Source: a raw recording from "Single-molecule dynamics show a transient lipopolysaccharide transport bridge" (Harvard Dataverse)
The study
The authors film single dye-labelled subunits (LptA, B, C, D or E) of the machine that carries lipopolysaccharide (LPS) from the inner to the outer membrane, in bacteria inferred to be live Escherichia coli, under several conditions.

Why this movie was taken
It is one of many recordings for tracking single molecules, an untreated control for cells given an inhibitor of LPS synthesis (LpxC). Yellow to white: LptB, the cytoplasmic ATPase of the inner-membrane complex (inferred from strain number; dye unknown), by TIRF, which lights only the cell side next to the coverslip. Blue: cell bodies from one inverted phase-contrast still taken about 39 s earlier and repeated in every frame; it cannot show change and may be offset. No stimulus during filming. 150 frames, 0.10 s apart, 0 to 15.2 s, the start of a 51 s recording. Spot-rich 30.7 µm crop, 0.080 µm per pixel, smoothed, static background subtracted, fixed contrast (brightest objects saturate), no bleach or drift correction. Spots may vanish by bleaching, blinking or leaving the lit zone; some may be dye on the glass.

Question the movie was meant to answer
How do individual LptB spots move or stay in place, and for how long are they seen, in untreated cells?

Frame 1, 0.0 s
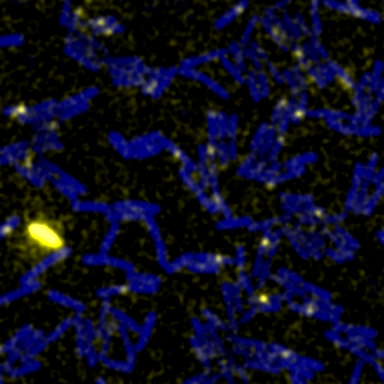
LptB is the ATPase of the machine that lifts lipopolysaccharide out of the inner membrane. In work on E. coli, an LptB dimer sits on the cytoplasmic face of LptF and LptG, and its ATP cycles push LPS through LptC onto a periplasmic bridge of LptA, which ends at LptD and LptE in the outer membrane. LptB's motion could therefore report its partners: free in the cytoplasm it should blur within a 0.1 s frame, in an unbridged inner-membrane complex it should drift, and in a complex tied to the outer membrane it should barely move. This recording asks which of these occurs, and for how long, when LPS synthesis is not inhibited.

At the start, labelled LptB appears as sparse, diffraction-limited spots, mostly on or beside the rod-shaped cells, some near cell ends. Many cells have no clear spot, as expected if only a small fraction of LptB carries visible dye, so the spots do not count the transporters. Brighter spots may hold more than one dye, and those off the cells may be dye on glass. The saturated, cell-sized body is not a single molecule; it is probably a damaged cell full of dye. One frame cannot separate bound from mobile LptB.

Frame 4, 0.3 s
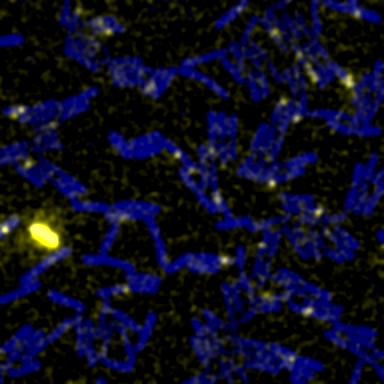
LptB already shows two kinds of behaviour within 0.3 s, so its molecules are probably not all in the same state. Some spots hold their place through every frame, including one on a slender cell near the centre of the field and one on a cell cluster farther right. That fits LptB held in a complex tied to the outer membrane, although slow inner-membrane drift or dye stuck to the glass could look the same over so short a time.

Other LptB spots shift: one at the end of a horizontal cell moves about 0.5 µm in the first 0.2 s and then stops, and one at a cell junction moves by a similar amount. On the small cell beside the saturated body, LptB wanders by about 0.2 µm per frame. If each is a single molecule, this is far too slow for free cytoplasmic protein and compatible with diffusion of an inner-membrane LptB complex. A few steps cannot show directed transport.

The brightest spot, on a cell left of the one below the cluster, dims, recovers and dims again while its centre shifts by up to about 0.4 µm. Blinking or motion blur could dim it, so dimming need not mean LptB has left its complex.

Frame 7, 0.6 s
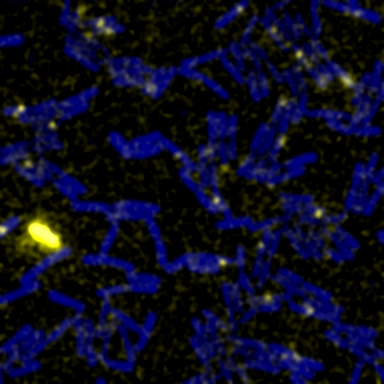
LptB molecules that hold their place are now also showing how short-lived their signals can be, so holding still and staying visible have to be read separately. One LptB spot, on the short cell beside a small cluster in the lower left part of the field, stays put through 0.4 s and is gone at 0.5 and 0.6 s. Another, at the edge of a cell pair right of centre, holds through 0.5 s and then fades almost to background. An abrupt loss with no prior movement fits bleaching or blinking of one or a few dyes. Release of LptB into the cytoplasm, where it would blur, is possible but cannot be told apart.

The spot on the right-hand cell cluster stays bright and still, which strengthens the case for restrained LptB but does not exclude dye on glass. The one at the end of a horizontal cell, which had shifted about 0.5 µm, now moves only about 0.2 µm, as a membrane complex that slows might; the pause is too brief to call capture. A spot near the middle of the field dims and returns in place, again like blinking. In the crowded upper right cells, an elongated signal becomes more diffuse and shifts slightly, perhaps from mobile LptB or overlapping molecules.

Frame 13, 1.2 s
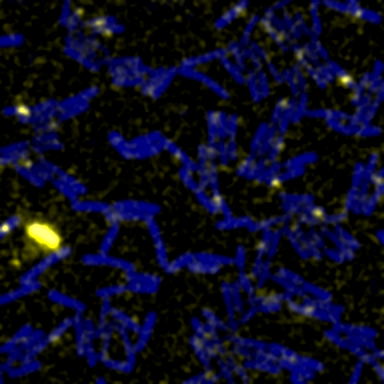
LptB signals turn over within tenths of a second while others stay confined, so many individual observations are brief even where LptB looks held. The spots on the slender central cell and the right-hand cluster remain in place through 1.2 s, lit in every frame. Over 1 s, free inner-membrane diffusion would probably have carried them visibly away, so a restrained complex is more likely. Restraint alone does not prove a bridge, because another E. coli inner-membrane protein, TonB, is confined to about 0.3 µm (PMC5147803), and stuck dye remains possible.

Elsewhere, LptB at the tip of a horizontal cell below centre vanishes between 0.6 and 0.7 s, most simply by bleaching or blinking. Another, on a cell to its lower right, wanders by 0.1–0.5 µm per frame until about 0.9 s and then fades, more like a mobile membrane complex that darkened or left the lit zone.

The spot at the cell pair right of centre relights by 0.9 s within about 0.4 µm of where it had faded and holds to 1.2 s, probably a dye leaving a dark state or LptB returning; these frames cannot show new complex assembly. A fainter spot emerging off the cells, near the saturated body, shows that appearance alone does not identify cellular LptB.

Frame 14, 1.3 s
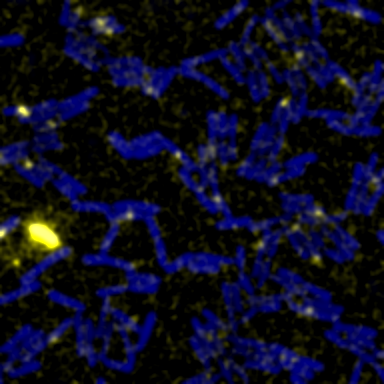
LptB spots keep their mixed behaviour: a few stay confined, while others move or change brightness within one 0.1 s step. The clearest mover is on the small cell beside the saturated body, where LptB has wandered along the cell since the start and now shifts about 0.5 µm in one step. That suits an LptB complex diffusing in the inner membrane and is much less than free cytoplasmic protein would usually cover, but the spot now touches the field edge, so its centre is uncertain.

On a horizontal cell left of centre, LptB becomes visible where there was only a faint haze. It could be a dye leaving a dark state, or LptB slowing or entering the lit zone; one frame cannot decide.

LptB at a junction right of centre drops to a faint remnant, and another on the upper right cells dims and stretches slightly. Bleaching or blinking probably explains the first, and motion may contribute to the second. The slender central cell and the right-hand cluster keep their LptB in place, extending their confinement to 1.3 s.

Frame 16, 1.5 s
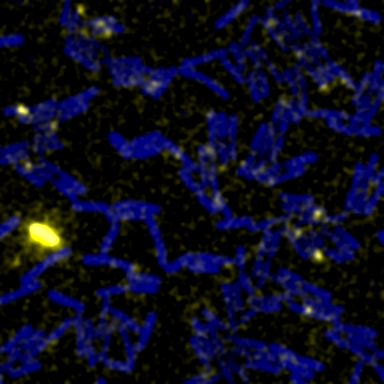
LptB is seen only briefly in many places here, while a smaller set stays confined. On the horizontal cell left of centre, the LptB that had just become visible is gone by 1.4 s, so it was seen in a single frame. Blinking, or a mobile LptB that slowed for one exposure, fits this better than stable binding.

LptB on the small cell beside the saturated body dims at 1.4 s and is lost by 1.5 s. It had been visible almost without a break since 0.0 s while wandering over roughly 0.7 µm, so it behaved like a mobile membrane complex; because it ended at the field edge, it may have moved out of view or bleached. The off-cell spot nearby also dims, a reminder that dye outside cells fluctuates similarly.

In the right-hand cluster, LptB holds its place to 1.5 s, and a neighbouring spot there brightens with little displacement, probably through dye recovery or better illumination. The slender central cell's LptB stays near its site but dims, which need not mean release.

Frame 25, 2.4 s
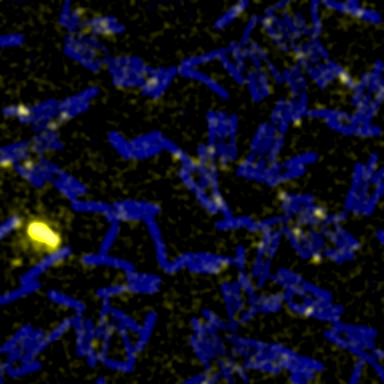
Confined LptB is now followed for longer: on the slender central cell it is still at the same site at 2.4 s, and the main spots of the right-hand cluster hold within about 0.2 µm, although one dims. LptB on the long cell at the left and on the cell below the cluster also stays put through changes in brightness. This duration strengthens the case for anchored complexes, but does not show that they span to the outer membrane.

On the upper right cells, LptB brightens by 1.8 s, then dims and recovers near one site, probably by blinking, though successive molecules could share the spot. On the small cell beside the saturated body, signal returns weakly at 1.6 s and again at the tip by 2.4 s. Permanent bleaching therefore no longer explains all its losses, unless a new molecule arrived.

The off-cell spot nearby also reappears in place, so its earlier fading was not final. Stuck, blinking dye can therefore mimic confined LptB.

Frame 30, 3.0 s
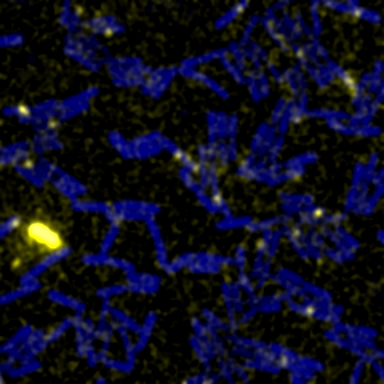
LptB keeps splitting into confined and shifting populations, and the confined one now lasts longer. The slender central cell, the right-hand cluster, the long cell at the left and the cell below the cluster each keep LptB at the same site to 3.0 s. Such persistence fits complexes held by a partner, perhaps the bridge, but the off-cell spot flickers in place over the same interval.

Mobility is best seen at the left field edge, where LptB advances inward along its cell by roughly 0.4 µm between 2.4 and 2.8 s while fading, as a diffusing inner-membrane complex could. On the narrow upper right cell, LptB is compact at 2.4 s and becomes a streak along the cell by 2.7–3.0 s. At 2.7–2.9 s two peaks about 0.9 µm apart are lit together, so a second molecule is likely, though rapid movement within one exposure could also spread the signal.

On the cluster's lower edge, LptB vanishes without travelling, dropping out by 2.6 s. The signal at the small cell's tip dims and returns by 3.0 s, favouring blinking there.

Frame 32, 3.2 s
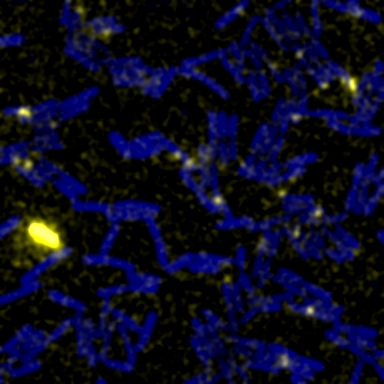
LptB on the narrow upper right cell appears to change from spread-out to localised: its streak at 3.0 s becomes a compact, brighter spot toward the streak's lower end by 3.1 s and stays near there at 3.2 s. A diffusing inner-membrane complex may have slowed or been captured by a partner, but two nearby dyes, with one going dark, would look the same. Two localised frames do not show bridge formation.

Near the middle of the field, three LptB spots are present at 3.0 s. One fades while its neighbour about 0.8 µm away, already lit, brightens, so this exchange is better read as separate molecules than as one jumping. The brighter neighbour then shifts about 0.2 µm by 3.2 s, while the third holds its place.

LptB returns on the left-hand cell pair, about 0.4 µm farther along the cell than where it faded near 2.8 s, which continues that apparent drift unless it is a new molecule. LptB on the slender central cell, in the right-hand cluster, on the long left cell and on the cell below the cluster remains confined to 3.2 s. LptB at the small cell's tip fades again, as does the off-cell spot nearby, so these losses do not demonstrate unbinding.

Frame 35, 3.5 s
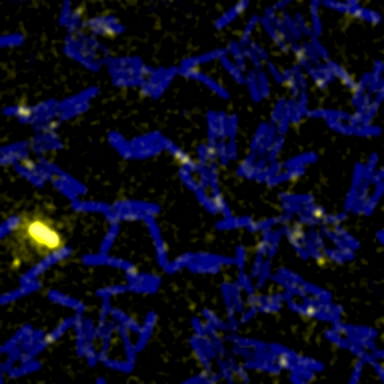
LptB that had become compact on the narrow upper right cell does not stay visible: it holds nearly the same place through 3.3 s, dims at 3.4 s, and by 3.5 s leaves only a faint streak along the cell. Its localised phase lasted about 0.3 s, too short to show lasting capture. Bleaching, blinking or renewed diffusion could end it.

The two LptB spots near the middle of the field stay separate to 3.3 s, then merge into one elongated signal between their sites. Slow membrane motion probably contributes, though unequal flicker of two unresolved dyes could do the same. On the left-hand cell pair, one of two neighbouring LptB spots shifts by a few tenths of a micrometre and is lost by 3.5 s, while the other stays exactly in place, so a mobile and a restrained LptB sit side by side.

LptB on the long left cell, in the right-hand cluster and on the cell below it remains confined; on the slender central cell it dims and spreads. The off-cell spot relights at its old site, again behaving like stuck, blinking dye.

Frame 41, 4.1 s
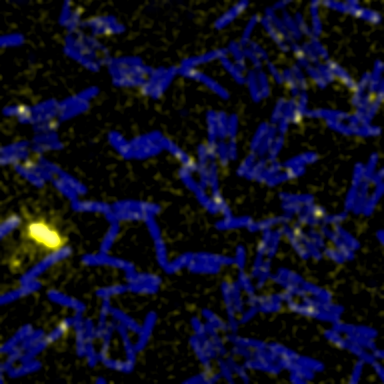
LptB on a thin cell at the lower left shows two molecules behaving differently side by side. One spot holds still throughout. A second signal emerges at 3.8 s about 1.4 µm along the cell, is clear by 3.9 s and brightest at 4.1 s, having edged about 0.4 µm farther away. Both sites are visible together in each of these frames, so two LptB molecules, one held and one possibly mobile, are more likely than one shuttling, even though their relative brightness alternates.

On the slender central cell, LptB is compact again at its old site, so its dimming and spreading at 3.5 s was not release. LptB in the right-hand cluster, on the cell below it and on the long left cell also remains confined, now to 4.1 s.

LptB on a cell near the bottom is lost in place by 3.7 s, consistent with bleaching or blinking. Another appears on the upper right cells by 3.9 s and holds to 4.1 s, too briefly to distinguish capture from dye recovery.

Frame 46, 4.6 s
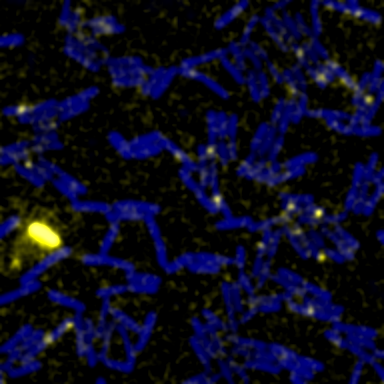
LptB on the thin lower-left cell is now clearly two molecules with different mobility. Both are lit in every frame from 4.2 to 4.6 s. The first stays within about 0.1 µm, while the second moves away along the cell until about 4.4 s, so their separation grows from about 1.6 to 2.0 µm. A restrained and a slowly diffusing membrane complex would look like this.

In the right-hand cluster, LptB becomes visible on the upper side by 4.3 s, and the lower-edge LptB, relit since about 3.3 s within 0.4 µm of the place where it had gone dark, brightens by 4.4 s. Both stay near their sites to 4.6 s. Dark-state recovery or arrival of mobile LptB that then became restrained would fit; neither shows new complex assembly. The long-lived cluster molecule remains beside them, as does LptB on the slender central cell and the cell below the cluster.

The LptB signal on the long left cell, elongated since the start, resolves at 4.3 s into two spots about 0.7 µm apart and then becomes more compact as the fainter one dims, so at least two molecules have shared that place. At an upper right junction, LptB stays put to 4.4 s, then fades by 4.6 s, probably by bleaching or blinking.

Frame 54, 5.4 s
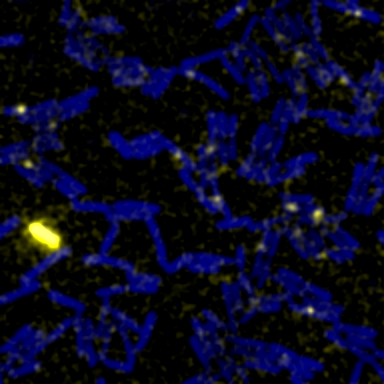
LptB on the narrow upper right cell keeps alternating between spread-out and compact: a faint streak at 4.9 s, a compact spot at 5.0–5.1 s, and by 5.3–5.4 s a spot about 0.9 µm farther along the cell. At 5.2 s both places are lit at once, so two flickering molecules explain the change at least as well as membrane-bound LptB that moves on; its compact phases still look too short for lasting capture.

On the thin lower-left cell, both LptB sites go dark between 4.6 and 4.7 s and stay dark. Loss in the same frame is less expected of independent dyes, so the cell shifting relative to the lit zone is possible, though coincidence is not excluded.

LptB on the long left cell, the slender central cell and the right-hand cluster remains confined to 5.4 s. The cluster's upper-side molecule also persists, now for over 1 s, while the lower-edge one dims in place. On the far upper right cells, another LptB fades over about 0.5 s without travelling. The off-cell spot is dark at 5.4 s.

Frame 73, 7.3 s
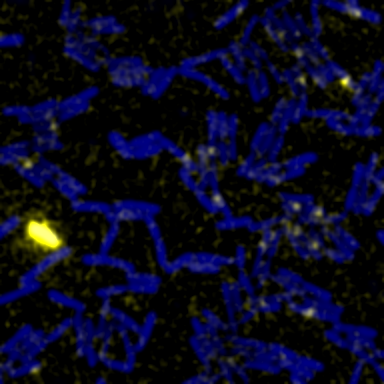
LptB on the narrow upper right cell keeps returning to one site: it is compact there at 5.7–5.8, 6.2–6.4, 6.7 and 7.3 s. At 6.0–6.1 s a second spot about 0.9 µm along the cell is lit with it, so at least two molecules share this cell, one mostly held. Signal about 2 µm beyond it at 6.0 and 7.0 s comes from the far upper right site that had faded by 5.4 s, relighting in place. The short compact phases noted earlier therefore do not rule out a lasting anchor.

LptB on the long left cell, restrained since the start, falls to about 60% at 6.0 s and is gone by 6.7 s. Two downward steps at one place fit loss of two dyes, as an LptB dimer could carry, rather than release. At the nearby field edge, another molecule moves about 1 µm toward the edge between 5.8 and 6.4 s before vanishing, perhaps out of view.

Left of the cell below the cluster, LptB is visible in most frames from 5.5 to 6.9 s while wandering over about 0.6 µm, compatible with membrane diffusion. LptB on the slender central cell and below the cluster persists to 7.3 s. In the cluster, the upper-side signal shifts, darkens at 5.6–5.7 s and returns about 0.5 µm away, either limited movement or a different molecule.

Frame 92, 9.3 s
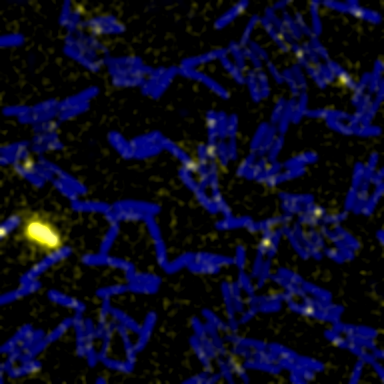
LptB on the narrow upper right cell now looks mainly held: its signal stays within about 0.3 µm of the favoured site in every frame from 7.4 to 9.3 s, despite dimming at 7.7 s and some blurring at 8.0 s. This strengthens the case for a lasting anchor there, though several dyes could use the same site.

A brighter LptB signal settles just left of the right-hand cluster. A dim spot has been there most of the time; at 8.4–8.6 s the signal doubles about 0.4 µm from it, falls, and from about 9.1 s stays bright. A second LptB arriving and becoming restrained, or a dye recovering beside the first, would fit. In the cluster, one upper-side molecule stays bright while its neighbour fades by 9.3 s without clear travel. LptB below the cluster persists, and on the slender central cell it is lit in every frame, dimming only at 9.3 s.

Shorter sightings continue. On a bent cell to the lower right of the saturated body, LptB appears abruptly at 8.2 s, stays within about 0.2 µm to 8.8 s and is gone by 9.0 s, a brief sighting of LptB that hardly moves. On the small cell at the field edge, signal comes and goes at 8.4–8.9 s and is bright at 9.3 s, shifting by up to about 0.7 µm; mobile LptB re-entering view, or blinking, would fit.

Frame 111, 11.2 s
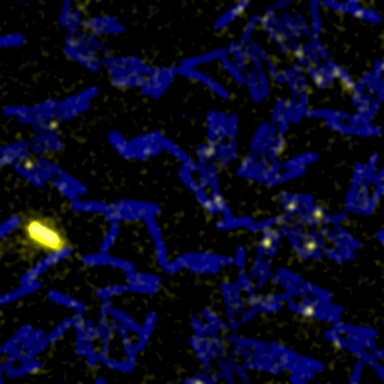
LptB on the narrow upper right cell leaves its favoured site: from 9.4 to 10.4 s the main spot sits about 0.7 µm up the cell, and from 10.5 s it lies about 0.4 µm beyond the site the other way. From 10.6 to 11.2 s two spots, finally about 1.5 µm apart, are often lit together and form the streak. At least two LptB molecules therefore share this cell; release of one into membrane diffusion is possible, but different molecules lighting in turn would do as well. Even a molecule held for about 2 s may not be held for good.

The bright LptB left of the right-hand cluster stays within about 0.1 µm throughout, so it now looks restrained. At the junction right of centre, LptB lights at 9.4 s within about 0.3 µm of where it was seen in the first 1.3 s, and is lost by 10.5 s: either a revisited site or dye recovery.

Elsewhere LptB also relights at old sites. On the slender central cell it is back by 9.4 s, and another spot appears about 1 µm from it from 10.2 s. In the cluster, the faded upper-side molecule recovers clearly by 11.2 s, favouring blinking; another appears lower in the cluster only at 11.2 s. LptB below the cluster persists. On the small edge cell, LptB shifts to the field edge and is gone by 9.7 s, by leaving view or bleaching.

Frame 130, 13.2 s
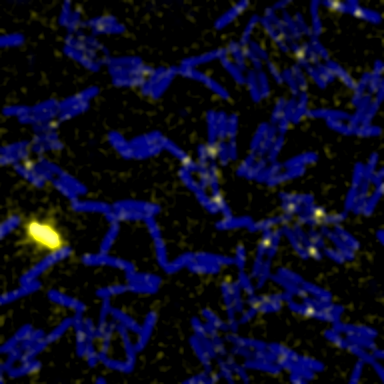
LptB on the narrow upper right cell localises again: the upper of its two signals goes dark by 11.3 s, leaving a compact spot at the lower end that stays within about 0.3 µm to 12.2 s, then fades and is lost by 13.2 s. Because both had been lit together, a held LptB left visible when a second dye went dark is likelier than recapture after diffusion. The final loss does not show unbinding.

In the lower part of the right-hand cluster, LptB wanders over about 0.6 µm, dims at 12.1–12.5 s and is clear again from 12.6 s, compatible with a slowly mobile, loosely restrained complex. On its upper side, a signal appears about 1 µm from an established molecule at 12.1–12.5 s and is gone by 12.6 s; the established one stays put and lit, so a second, briefly visible LptB is likelier than a jump.

LptB on the slender central cell, below the cluster and just left of it remains confined. Above the saturated body, LptB blurs at 12.2 s, then sharpens in place, arguing against permanent release. On the upper right edge cell, LptB appears at 12.6 s and shifts about 0.6 µm by 13.2 s, compatible with membrane diffusion.

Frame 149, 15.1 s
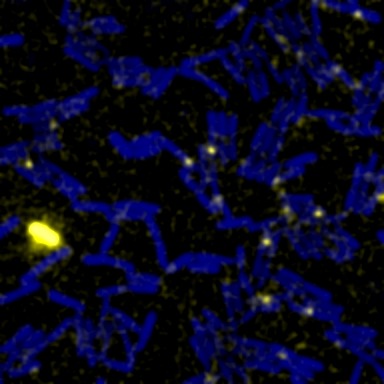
Even after 15 s, many LptB signals remain at their original sites. Those on the slender central cell, in the right-hand cluster, below it and above the saturated body are lit in practically every frame with undiminished brightness. Such persistence favours anchored complexes over free inner-membrane diffusion, although stuck dye, or several dyes at one site, remains possible.

The clearest mover is at the cluster's lower edge. Its LptB holds for several frames, then slides about 0.9 µm along the cell between 14.1 and 14.6 s while bright, and is lost by 14.8 s. A membrane complex that came loose would fit; a single slide does not show directed transport. On the cluster's upper-left side, two close signals about 0.8 µm apart are lit together at 13.7–14.1 s, so two molecules probably share that area; both are lost by 14.4 s, and one signal relights nearby at 15.0 s. On the upper right cells, a second site about 1.9 µm from a persistent one is lit from 13.6 s while the first still shows, which argues against one LptB jumping.

On the narrow upper right cell, LptB signal returns from 13.3 s, so its loss at 13.2 s was not final unless another molecule arrived. Left of the cell below the cluster, LptB lights at about 14.3 s and holds to 15.1 s, through capture or dye recovery.

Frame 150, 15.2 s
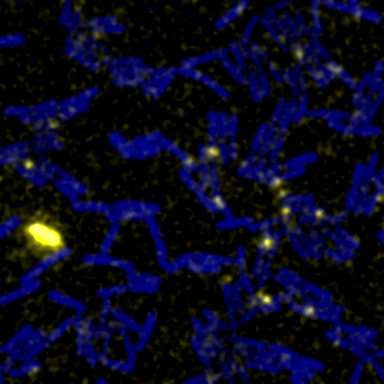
LptB shows no clear change of state in this last 0.1 s: its restrained molecules hold their sites. In the right-hand cluster, below it, and on the neighbouring cell where LptB had recently lit, the spots move by less than about 0.1 µm. LptB on the cluster's left side looks more compact, but one frame cannot tell slowing from flicker. On the upper right edge cell LptB dims in place, more like ordinary fluctuation than release; at the right field edge it dims with a shift of about 0.3 µm that the edge makes uncertain.

Over the 15 s, most LptB sightings in these untreated cells are brief, some spots shift in ways compatible with inner-membrane diffusion, and about ten sites persist almost without a break. That fits a mix of mobile and anchored complexes, probably including bridged ones. The persistent sites do not grow dimmer, so general bleaching is slow here, and many short sightings probably end by blinking, blurring or leaving the lit zone. Visible times are still not binding lifetimes. All the persistent sites lie on cells, which argues against random dye on the glass as the main cause but does not exclude dye stuck to cells. Whether the anchoring depends on LPS supply needs the inhibitor-treated recordings.

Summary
LptB is the ATPase on the cytoplasmic face of the inner-membrane LPS exporter. In other work on E. coli, its ATP cycles push LPS along an LptA bridge to the outer membrane. LptB tied to a bridge should therefore barely move, unbridged membrane complexes should drift, and free protein should blur.

Labelled LptB appeared at 0.0 s as sparse spots. By 0.6 s some had been lost without moving, while others held still. Over the movie most sightings were brief, but about ten sites persisted to 15.2 s. Those on the slender central cell, in the right-hand cluster, on the cell below it and above the saturated body were lit in practically every frame and did not dim overall. LptB on the long left cell stayed in place until it fell to about 60% at 6.0 s and was lost by 6.7 s. Just left of the cluster, a brighter LptB signal settled from about 9.1 s and stayed. LptB on the narrow upper right cell alternated between compact spots and streaks in which two spots were often lit together. This fits a mix of anchored and mobile complexes without showing which are bridged.

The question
The movie answers partly. LptB behaves in at least two ways. The steadiest spots scatter by only about 0.05 µm over 15 s, while others move 0.4–1 µm within about a second, as an inner-membrane complex could. Confinement shows best when 0.0, 3.5, 9.3 and 15.2 s are compared; movement shows best at the cluster's lower edge at 14.1–14.6 s and at the left field edge at 5.8–6.4 s.

Many sightings last from one frame to about a second, while about ten sites stay occupied almost continuously for 15 s. These are visible times, not binding lifetimes, because dye bleaches and relights and several molecules may share a site. The persistent sites all lie on cells, which cover about half the field, so random dye on the glass is unlikely to explain most of them. It is not excluded, since another untreated recording has two long-lived spots off the cells. Tight confinement also does not by itself prove a bridge; fractions and diffusion rates need full tracking.

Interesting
1. LptB returned to places it had left. At the junction right of centre it was seen at 0.0–0.5, 0.9–1.3 and 9.4–10.4 s within about 0.4 µm. Left of the cell below the cluster it was bright at 0.0 s and again at 15.2 s within about 0.3 µm, but wandered elsewhere on that cell at 5.5–6.9 and 11.9–12.9 s, which disfavours one fixed, blinking dye there. Mobile LptB may revisit export sites. Recurrence: fairly sure; cause: unsure. Test: bleach the spot and look for refilling, with fixed cells measuring blinking.

2. LptB on the narrow upper right cell held one site at 7.3–9.3 s, then appeared about 0.7 µm away at 9.4 s and 0.4 µm to the other side by 10.5 s. A complex may be captured and released, but two or more molecules were present, as simultaneous spots at 2.7, 6.0 and 11.1 s show. Confidence in capture: low. Test: sparser labelling, faster frames and co-imaging with LptD, with and without LpxC inhibitor.

3. On the thin lower-left cell, one LptB held still while another moved away, their separation growing from about 1.4 to 2.0 µm at 3.8–4.4 s; both went dark between 4.6 and 4.7 s. The cell may have shifted relative to the lit zone, or it was coincidence. Two behaviours: fairly sure; joint loss: low confidence. Test: simultaneous membrane marker and widefield imaging.

